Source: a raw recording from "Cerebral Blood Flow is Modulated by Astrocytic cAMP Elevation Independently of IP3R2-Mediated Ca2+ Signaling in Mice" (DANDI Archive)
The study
The authors ask whether raising cAMP in astrocytes, cells that wrap the brain's blood vessels, changes vessel diameter, and whether calcium release through IP3R2 is needed. bPAC, a bacterial enzyme that makes cAMP under blue light, was expressed in mouse cortical astrocytes by AAV.

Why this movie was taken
It is one of a set of recordings of IP3R2 wild-type and knockout mice given the same light pulse. This one is a wild-type female, 15 weeks, awake; somatosensory cortex from above, one-photon macroscope. Albumin-mScarlet labels blood plasma, so surface vessels are bright; neither cAMP nor calcium is shown. Left: fluorescence. Right: smoothed change from the first 14 s, -5% (black) to +5% (white), mid-grey none. Bright lines on both walls mean widening, dark lines narrowing, one of each movement. Blue light: 14.2-15.2 s; its leak into the camera can dim all vessels then. Clip: 0-89.4 s, 150 frames, 0.6 s apart, each averaging three raw frames; an excerpt of a longer recording. Sideways shifts were corrected and broad brightness changes divided out; slow even brightening can come from background bleaching. Scale not recorded.

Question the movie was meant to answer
Does the diameter of surface vessels change after the light pulse, and if so in which vessels, in which direction and when?

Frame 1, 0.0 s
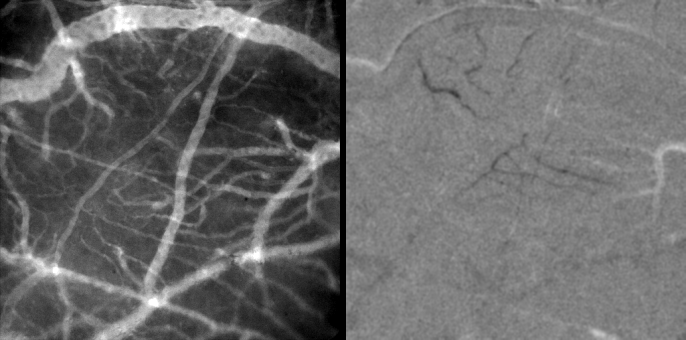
The system is the surface blood supply of awake mouse cortex: pial arteries bring blood and send branches down into the tissue, and veins collect it. Albumin-mScarlet fills the plasma, so vessel lumens shine while the astrocytes, whose endfeet wrap vessels within the cortex, stay unseen. The broad, mottled trunk is probably a vein; the straight vessels meeting or crossing it could be arteries or veins, since shape alone cannot settle this. Arterial smooth muscle sets calibre, relaxing or contracting in response to signals from neurons, endothelium and astrocytes, whereas veins have little muscle and mostly follow pressure passively. The blue pulse at 14.2 s should make bPAC raise astrocytic cAMP, which asks whether that alone moves the vessel wall in an animal with intact IP3R2.

At this point no light has been given, so the network is at rest but not still. Some fine branches beneath the trunk and in the middle of the field read darker than their 14 s average, across their whole width, which could mean slightly narrower lumens or blood richer in unlabelled red cells. A vessel at the field's edge is pale across its width, and the trunk mainly along one wall, which fits a slight shift or brightness change better than symmetrical widening. Any response to light must exceed these fluctuations.

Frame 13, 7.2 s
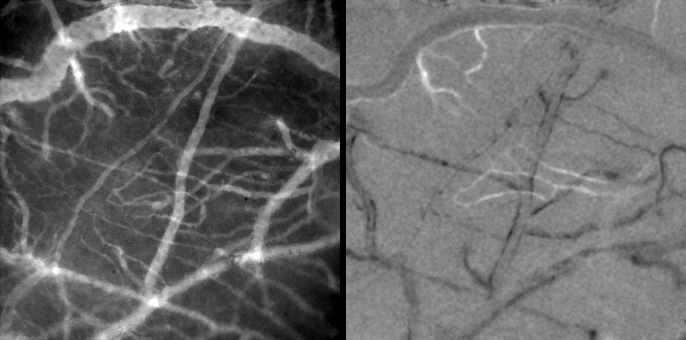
The resting circulation keeps fluctuating before any light, and different vessel families change at different times. The long central vessel lightens along both walls by 4.8-6.0 s, with its lumen about 6% wider, then turns dark along its length at 7.2 s. Paired wall signals that reverse like this point to an artery with active muscle, although a passive pressure change could also move a vein's walls.

At 7.2 s the fine branches beneath the trunk and the looping branches in mid-field are brighter than average, the opposite of their state at 0 s, while the central vessel and many of its neighbours are darker. Such opposite, branch-by-branch changes argue against a uniform brightness artefact. In fine vessels that change across their whole width within a frame or two, shifting red-cell content, which displaces labelled plasma, probably contributes, as might small focus changes. A light response will need to outlast these reversals.

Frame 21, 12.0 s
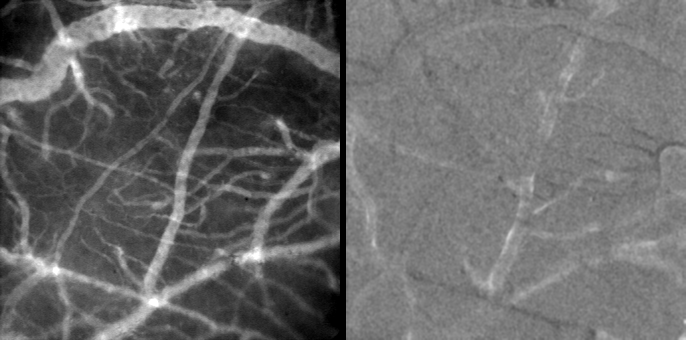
The resting circulation shows two kinds of change here. The central vessel holds a narrowing for about 3-4 s, its walls dark on both sides from 7.2 to 10.2 s, about 6-7% below its resting width, and fading by 11.4 s. This fits spontaneous constriction and relaxation of arterial smooth muscle and makes an artery likely.

A second change probably reflects plasma passing through. The upper of the fine mid-field branches that were bright at 7.2 s loses that signal by 7.8 s and its lower neighbour by 8.4 s, while the larger hooked vessel they join flashes at 7.8 s; brightness also leaves the small branches beneath the trunk as a streak runs along the trunk's near wall. Such small-to-large transfer fits red-cell-poor blood draining through veins, strengthening that reading of the trunk.

By 12.0 s the central vessel and its side branches turn pale within 0.6 s. The central lumen has crossed from narrowed to slightly wider than rest, so the paleness is probably the start of a new dilation, although altered blood content may add to it. The light pulse is still to come.

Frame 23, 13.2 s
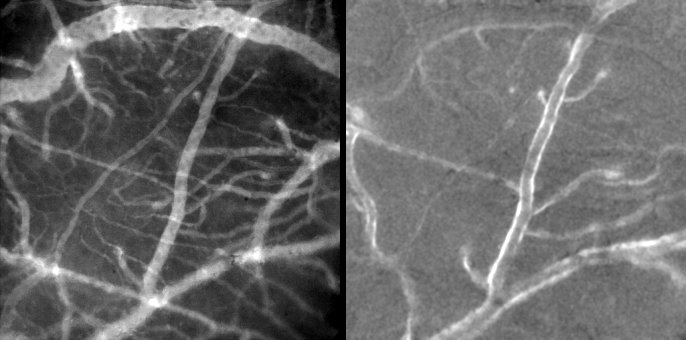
The arterial tree is dilating before any blue light has been given. The central vessel now has a sharp bright line along each wall with a core near its average, and these lines strengthen from 12.0 to 13.2 s as its lumen reaches about 13% above resting width. Its side branches, the vessel crossing to it from the left margin, the left-edge vessel and the large vessel running to lower right brighten with it, so this connected set behaves as one arterial family. The trunk shows no paired wall change, as expected of a vein.

Such coordinated relaxation of smooth muscle is probably vasomotion or a brief arousal or movement response; in awake mice locomotion drives robust arterial dilation [PMC7556878]. Separately, fine branches beneath the trunk flash at 12.6 s and fade as a thin streak appears along the trunk, probably draining plasma. Since the pulse comes at 14.2 s, dilation already under way cannot be credited to cAMP.

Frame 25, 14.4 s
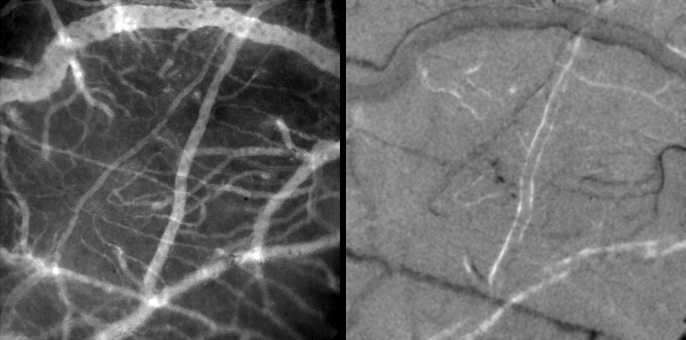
The arterial tree is still dilated as the blue pulse begins, and nothing yet can be credited to cAMP: the light has been on only a fraction of a second, too briefly for a new arterial response to be recognised, and this widening began earlier. The central artery and the large lower-right artery keep bright lines on both walls, although weaker than at 13.8 s. The left-edge artery, already fading at 13.8 s, has lost most of its brightness, and the side branches have weakened.

At 14.4 s the trunk, the long diagonal vessel and the vessel running beneath the central artery's lower end turn dark, mostly across their width and within one frame. Blue leak reducing contrast explains this better than sudden constriction. Leak should not change where a lumen reaches half its brightness, and by that measure the central artery has fallen from about 13% to 6% above rest, so its dilation really is subsiding. Leak is not the whole story elsewhere either: the hooked vessel began darkening at 13.8 s, before light, while fine branches below the trunk brighten despite it, so changing red-cell content probably contributes.

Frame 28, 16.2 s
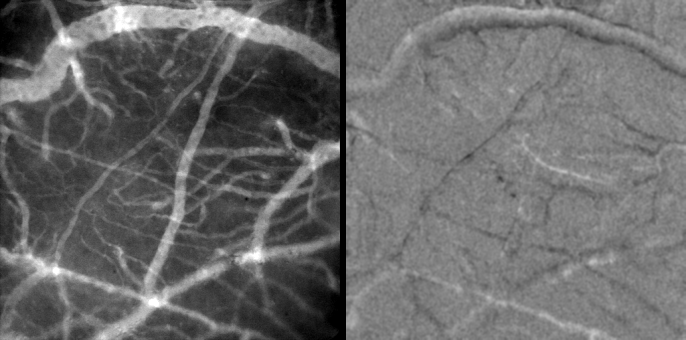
The arteries have returned close to their resting calibre just as astrocytic cAMP should be starting to rise, so the arterial tree shows no light response yet. The central artery's paired wall lines fade sharply at 15.0 s, return weakly at 15.6 s and are essentially gone at 16.2 s, after the light has ended. The lower-right artery keeps only patches. Because this recovery began before the pulse, it is probably smooth muscle regaining tone after the spontaneous dilation.

The long diagonal vessel does something new: it stays dark after the pulse, its lumen about 5-8% narrower than at rest, and a thin tributary near its lower end is dark with it. This narrowing starts with the light, but 1-2 s is early for a cAMP effect and its cause is open. The trunk's darkness lifts by 15.6 s, as leak predicts; at 16.2 s one trunk wall is bright and the other dark, which fits a small displacement better than widening. The vessel beneath the central artery stays dark at 15.6 s, then brightens. Rapid reversals there, in the hooked vessel and in the branches beneath the trunk suggest changing red-cell content, probably unrelated to cAMP.

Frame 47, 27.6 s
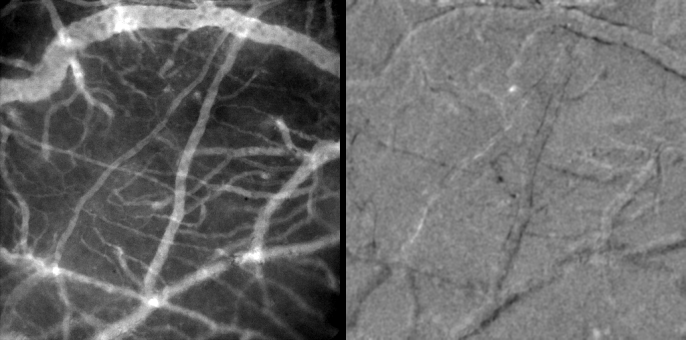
No sustained dilation has appeared in the arterial tree up to 12.4 s after the light ended; if cAMP has risen, these vessel walls do not yet clearly show it. The central artery instead keeps cycling: slightly widened at 17.4-18.0 s, dark on both walls at 19.8 s, near recovery by 24.0 s, briefly about 4% wider at 24.6 s, then narrowing again by 27.6 s. These swings resemble those before light, so spontaneous vasomotion remains the likeliest cause.

The long diagonal vessel behaves differently. Its two walls are dark at 17.4-19.8 s, when its lumen is up to 13% narrower than at rest; it is still about 7% narrow at 24.0 s, regains resting width near 26.5 s and is slightly wide by 27.6 s. This is real narrowing lasting about 10 s, more than leak or passing plasma alone. A thin tributary of this vessel and the upper mid-field branches darken over the same seconds, so the change spans several vessels outside the arterial family. Its start at the light allows a light effect, but one trial cannot separate that from slow tone or reduced venous filling.

The branches beneath the trunk switch dark, bright and dark again between 18.0 and 21.6 s, and mid-field branches flash at 19.8 s, still consistent with changing red-cell content. The trunk's dark edges could reflect displacement or slight narrowing.

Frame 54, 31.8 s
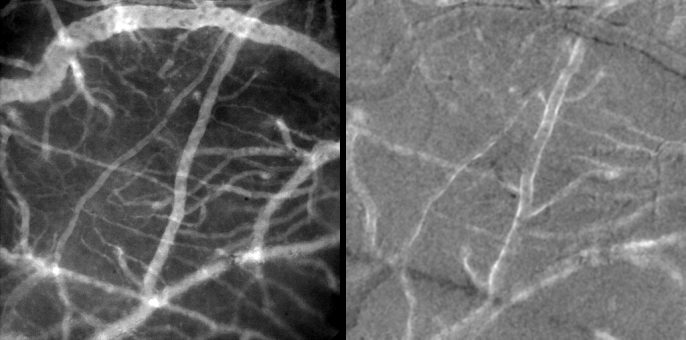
The arterial tree dilates abruptly, about 16 s after the blue light ended. The central artery is still mostly narrowed at 30.0 s and near baseline at 30.6 s. By 31.2 s its walls are turning bright, and by 31.8 s paired bright lines run along its upper and middle course; its lower end brightens mainly on one side, so slight displacement may contribute there. Its side branches, the crossing vessel, the left-edge artery and the lower-right artery brighten too, while the trunk does not widen. This is largely the family that dilated before light, and such a rapid, shared onset again suggests an arousal- or movement-related relaxation of smooth muscle. A delayed cAMP effect remains possible; persistence beyond the earlier few seconds would favour it.

The long diagonal vessel is already about 3-5% wider than at rest from 27.6 s, before the arteries open, and reaches about 8% by 31.8 s, following its own time course. Mid-field branches and the hooked vessel darken briefly at 28.2-28.8 s, probably as red-cell-rich blood drains through veins.

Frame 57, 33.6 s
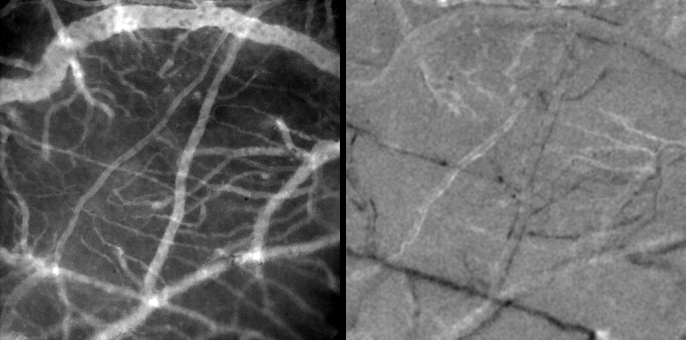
The arterial tree loses its dilation within about 2 s, so this widening was not the sustained one that a delayed cAMP response would favour. The central artery's paired bright walls strengthen at 32.4 s, mostly fade by 33.0 s and give way at 33.6 s to thin dark lines, on both walls of its lower half but mainly one above, suggesting slight narrowing with some displacement. Its side branches, the crossing vessel and the left-edge artery darken too. The rise and fall are about equally quick and pass through intermediate states, and each frame averages several heartbeats, so a short cycle of muscle tone fits better than pulsation, though slower pressure changes could contribute.

The long diagonal vessel instead shows clearer bright lines on both walls at 33.0-33.6 s, about 10% above resting width, supporting real widening that has built since 27.6 s. Spontaneous tone or venous filling could explain it. The vessel beneath the central artery's lower end darkens strongly across its width without becoming narrower, so more red cells are the likelier cause. Branches beneath the trunk and those feeding the hooked vessel brighten, probably with plasma-rich blood.

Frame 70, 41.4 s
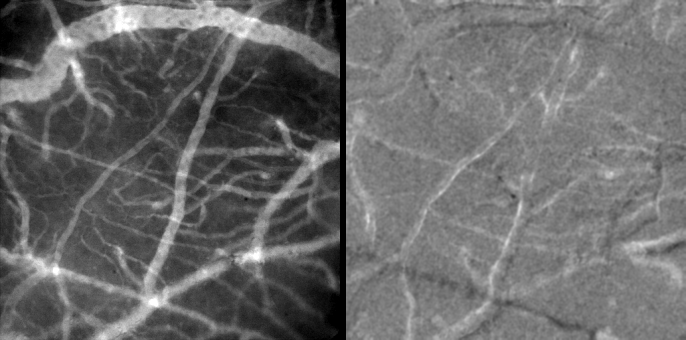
The long diagonal vessel now holds its widening, the first widening to outlast the short cycles of its neighbours. Its two walls stay bright in every frame from 33.6 to 41.4 s, about 6% above resting width when weakest, near 35 s, and about 13% when clearest, at 40.2 s. It follows the roughly 10 s narrowing that began with the light. This narrow-then-wide sequence makes a delayed light or cAMP effect worth considering, but slow spontaneous tone or passive filling remain possible. A thin tributary and the upper mid-field branches brighten over the same period, so the slow change is not confined to one vessel.

The central artery keeps cycling: narrowed on both walls at 34.8 s, near rest by 36.0-37.2 s, dark again in its upper part at 40.2 s, and bright at 41.4 s at its top and, mainly along one wall, lower down, while the left-edge artery brightens too.

Two long mid-field branches and the hooked vessel they join darken across their width at 36.0-37.2 s, then largely recover by 39.0 s, while neighbouring tributaries stay bright; red-cell-rich blood draining from one territory fits best.

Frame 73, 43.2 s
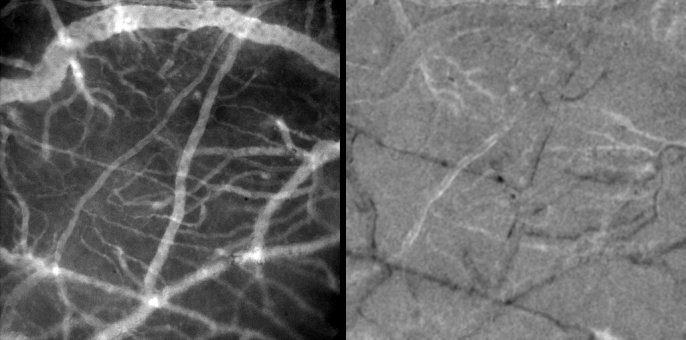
The connected arterial family goes through another rapid widening and reversal while the long diagonal vessel stays wide. By 42.0 s the central artery has paired bright walls along most of its course, strongest on one side lower down, and the left-edge artery and crossing vessel are bright too. The central artery fades at 42.6 s, when the other two are already near rest. By 43.2 s those two are dark, as are the central artery's middle and its upper side branch. The smaller members of the family therefore turn slightly before the central artery, as expected if tone changes first in the branches.

The diagonal vessel keeps both walls bright throughout, even where the darkening crossing vessel meets it, so neither focus nor an even brightness drift explains its widening. It swells to about 16% at 42.6 s, just after the arterial peak, and eases to about 11% by 43.2 s, so it follows the fast cycle weakly and late. A slowly filling vein would do this, although an artery with separate tone could too; a cAMP effect remains unproven.

Branches beneath the trunk brighten at 43.2 s, probably plasma-rich blood again.

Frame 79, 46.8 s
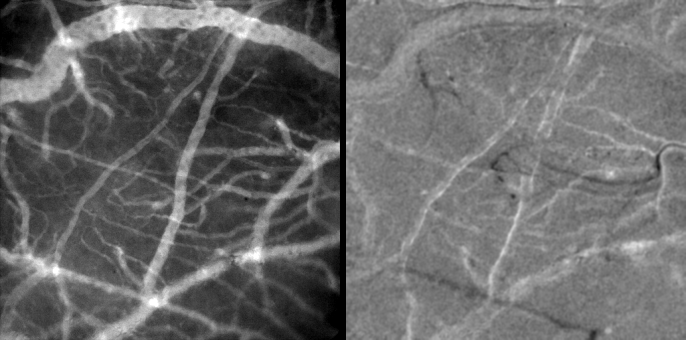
The central artery narrows, then swings to widening within about 1.2 s, while the long diagonal vessel stays wide. The artery's walls are already dark at 43.2 s, clearest as a pair at 45.0 s and still dark at 45.6 s. At 46.2 s it is near rest, and at 46.8 s bright walls appear, paired in its upper part but mainly one-sided lower down. A narrowing held for over 2 s fits a cycle of muscle tone, though slower pressure changes remain possible. The lower-right artery brightens too, with fainter paling of the crossing and left-edge vessels.

The diagonal vessel remains about 8% wide even at the artery's narrowest, and by 46.2 s the brightness spans more of its length. A delayed cAMP effect remains possible but unproven.

A mid-field branch darkens at 46.2 s; by 46.8 s its dark stream continues into the hooked vessel alongside a bright one. Poorly mixed streams from separate tributaries would explain this and support a draining vein.

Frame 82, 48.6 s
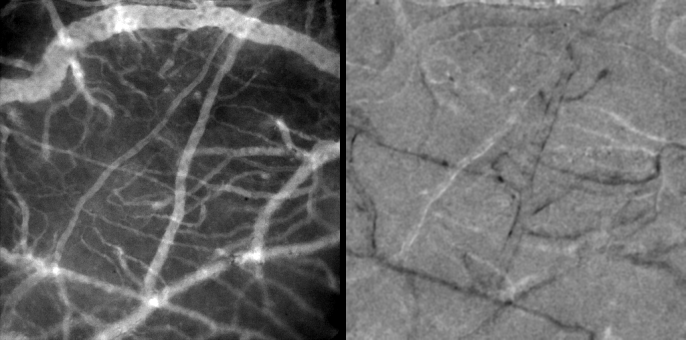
The central artery completes another swing from widened to narrowed while the long diagonal vessel stays wide. The artery's walls remain bright along most of its course at 47.4 s, return near rest at 48.0 s and darken by 48.6 s, paired in places near its top but one-sided lower down, so slight displacement probably contributes. Its side branches, the crossing vessel and the left-edge artery darken with it. This orderly sequence, with widening peaks near 42.0 and 47.4 s, about 5 s apart, fits vasomotion, which in awake mouse cortex spans 0.05-0.25 Hz and is strongest in arterial walls [PMC12361817], though it does not exclude pressure.

The diagonal vessel keeps both walls bright along its middle and lower course, about 9-13% above resting width, while its upper end gains only about 3-5% and fades by 48.6 s. Its widening is sustained but weaker toward the trunk, and a cAMP effect remains unproven.

The dark stream from the mid-field branch persists into the hooked vessel for over 2 s, while branches above it stay bright, further supporting separate tributaries carrying blood of different red-cell content.

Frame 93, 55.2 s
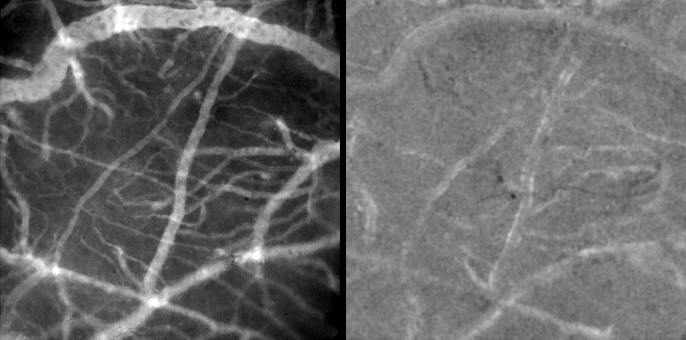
The long diagonal vessel's widening peaks again and then dips. Both walls brighten along almost its whole length, up to the trunk, at 51.0-51.6 s, reaching about 13% above resting width by 52.2-52.8 s; they thin by 54.0 s, when about 4% remains, and by 55.2 s show only a faint, mainly full-width paleness with the lumen about 6% wide. A drop this quick argues against bleaching, and slow cycles of tone or filling on a raised calibre fit it. A cAMP contribution cannot be excluded.

The central artery keeps its faster rhythm: near rest at 49.8 s, slightly widened at 52.2 s, narrowed by 52.8 s and most clearly on both walls at 53.4-54.0 s, then widened at 55.2 s with the crossing and left-edge vessels. The diagonal vessel's dip follows this arterial narrowing by about a second, so the two are not fully independent.

Branches beneath the trunk switch from dark to bright at 53.4-54.0 s and back by 55.2 s, probably draining plasma-rich blood again.

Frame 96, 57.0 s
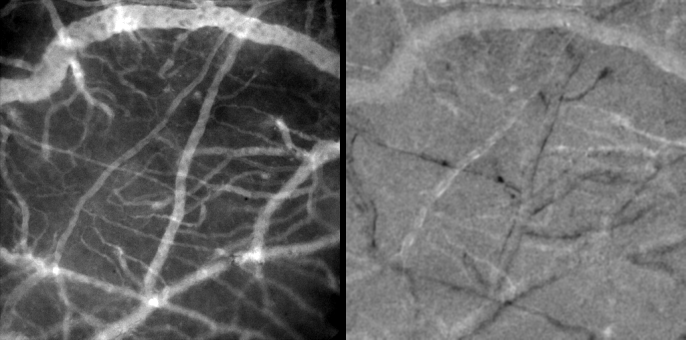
The arterial family peaks in another dilation and then narrows, with its smaller branches leading. At 55.2 s the left-edge artery is already close to its full brightness while the central artery is only about half way. The central artery's walls brighten along nearly its whole length at 55.8 s, paired in the upper and middle course but mainly one-sided lower down. At 56.4 s it is still pale, yet the crossing vessel and upper side branch are already darkening. By 57.0 s these, the left-edge artery and several mid-field branches are clearly dark, and the central artery has thin dark walls, paired only in places. Tone that changes first in small branches and spreads upstream would fit, as described for stimulus-evoked dilation in awake mice [PMC7481125]; changing red-cell content may add to the thin vessels' darkening.

The long diagonal vessel widens again by 57.0 s along its middle and lower course, from about 6% to 9%, roughly a second after the arterial peak. Widening while the arteries narrow argues against simple shared pressure but allows delayed passive filling; a cAMP effect remains unproven.

The trunk pales across its width without paired wall lines, so plasma content or slow brightening is likelier than dilation.

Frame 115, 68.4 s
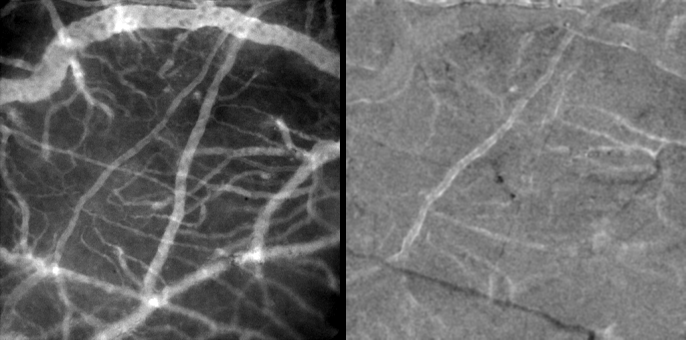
The long diagonal vessel widens again about 50 s after the light. Its paired bright walls and extra width nearly vanish by 58.8 s, return in part by 60.6 s, strengthen from 64.8 s and reach along its whole length to the trunk by 66.6-68.4 s, when its middle is about 14% wider than at rest. A raised calibre with slow cycles on top, probably fluctuating tone or filling, fits better than one brief transient. A prolonged cAMP effect remains possible, but the 14 s of baseline is too short to show whether such slow cycles were already present.

The central artery stays narrowed to 60.6 s, pales in its upper part at 62.4 s, darkens again at 64.8-65.4 s and is near rest by 68.4 s. The lower-right artery brightens along one wall and darkens along the other near 58.8-62.4 s, which is a small sideways displacement; its width stays at rest. The vessel beneath the central artery's lower end darkens strongly by 68.4 s without narrowing, probably through more red cells.

The hooked vessel's lower stream goes from bright at 58.8 s to dark at 62.4-66.6 s, again consistent with draining blood of changing red-cell content.

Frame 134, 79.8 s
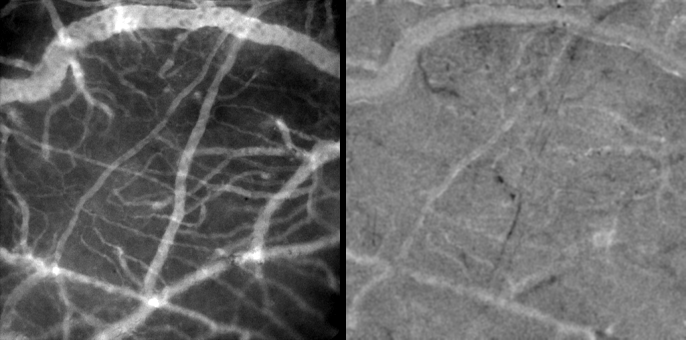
The long diagonal vessel loses most of its widening about a minute after the light. It is widest near 69.0 s, about 16% above rest; its paired bright walls remain clear at 70.2 s, weaken by 72.0 s and nearly vanish at 73.2 s, then after a partial return at 74.4-75.0 s only a faint pale band is left at 78.6-79.8 s. Another slow cycle is ending, and leftover paleness without wall lines could be plasma content or bleaching, so a prolonged cAMP effect gains no support.

The central artery still cycles faster: widened by about 4-5% at 70.8-71.4 s, partly narrowed at 72.6-75.0 s, more strongly widened on both walls at 76.2 s, then darkened by 78.0 s, mainly one-sided lower down. The left-edge and crossing vessels follow the same dark-bright-dark order around 76.2 s, again fitting spontaneous or arousal-related changes in tone.

The vessel beneath the central artery's lower end goes dark, pale, dark and pale across its width, and the trunk pales with it at 74.4 and 79.8 s. This favours changing red-cell content over narrowing, and suggests that it and perhaps the diagonal vessel it meets are veins.

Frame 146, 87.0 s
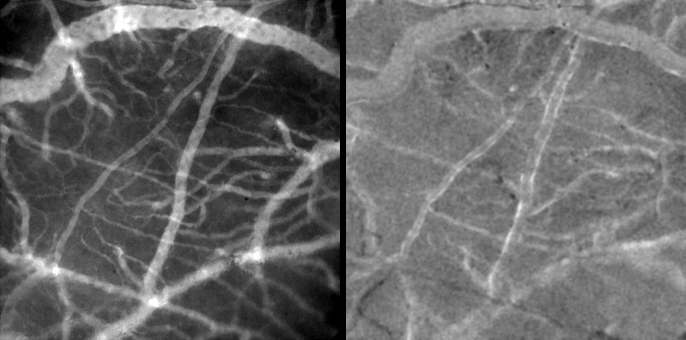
The arterial family dilates sharply by 87.0 s, about 72 s after the light ended. The central artery shows only brief, weak palings at 81.0 and 82.8 s and thin dark walls at 84.0-85.8 s, then bright walls along its whole length at 87.0 s, paired above and mainly one-sided lower down. A right-hand side branch, the crossing and left-edge vessels and the lower-right artery brighten with it. The trunk shows no matching widening. This shared onset resembles the dilation before light, so arousal, movement or vasomotion remains likelier than cAMP.

The long diagonal vessel strengthens gradually from 81.0 s, regaining paired bright walls by 84.6 s, even while the central artery is narrowed. Its widening therefore recurs, so the fading at 79.8 s was a trough rather than an end. Separate muscle tone or slow venous filling could explain this; a prolonged cAMP contribution remains unproven.

Dark streams in mid-field branches reach the hooked vessel at 82.2 s and then weaken, again fitting red-cell-rich venous drainage.

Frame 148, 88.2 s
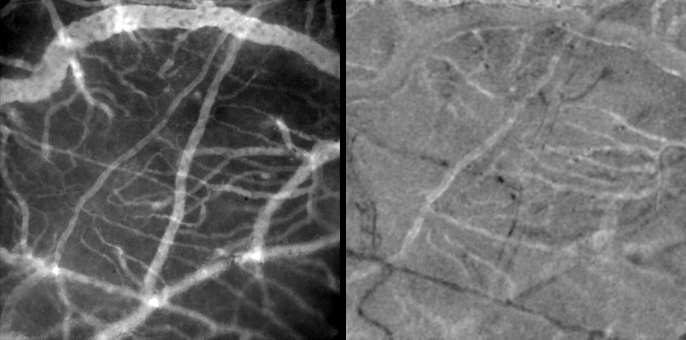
The arterial family's dilation collapses within about 1.2 s, so the 87.0 s widening was another brief swing rather than a late sustained response. The central artery's bright walls weaken by 87.6 s and give way at 88.2 s to thin dark lines, paired in its upper course, showing slight narrowing. Its upper side branch and the crossing and left-edge vessels darken too, while the lower-right artery loses its brightness. Smooth muscle regaining tone probably explains this, although pressure may contribute.

The long diagonal vessel eases only from about 12% to 9% above resting width, so it responds little to this swing, at least within a second. Its widening began long after the light and recurs slowly, so delayed cAMP, separate tone and venous filling cannot be told apart here.

The vessel beneath the central artery's lower end stays dark along its core while its width holds at or slightly above rest, so red-cell-rich blood explains it better than constriction. Mid-field branches brighten toward the hooked vessel, probably with plasma-rich drainage.

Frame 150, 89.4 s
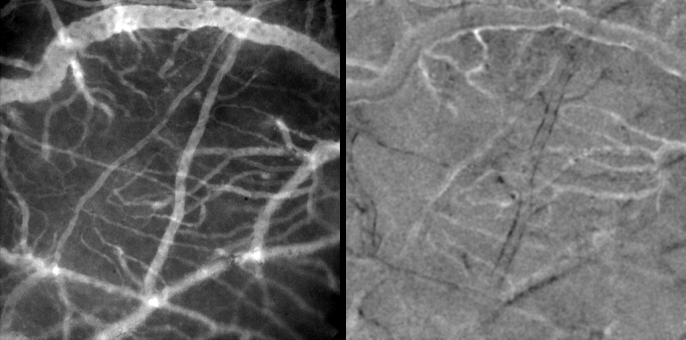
The arterial family's brief dilation ends in narrowing. The central artery's dark walls are clearly paired along most of its course by 88.8-89.4 s, about 5% below resting width, while the crossing vessel is darkest at 88.8 s and already recovering. Smooth muscle regaining tone fits best. The long diagonal vessel also loses its paired walls, leaving a thin pale band about 5-6% wide, so it eases about a second after the arteries and is not fully independent of them.

Branches beneath the trunk flash at 88.8 s and fade as the trunk's lower wall brightens, probably plasma-rich drainage. Paler edges on parts of both trunk walls at 89.4 s come with a width only about 1% above rest, close to its resting scatter, so venous filling is not established. The dark core of the vessel beneath the central artery also fades.

In this excerpt, arteries cycle before and after light without sustained shared dilation. The diagonal vessel's early narrowing and delayed, recurring widening cannot be assigned to cAMP from one short-baseline recording.

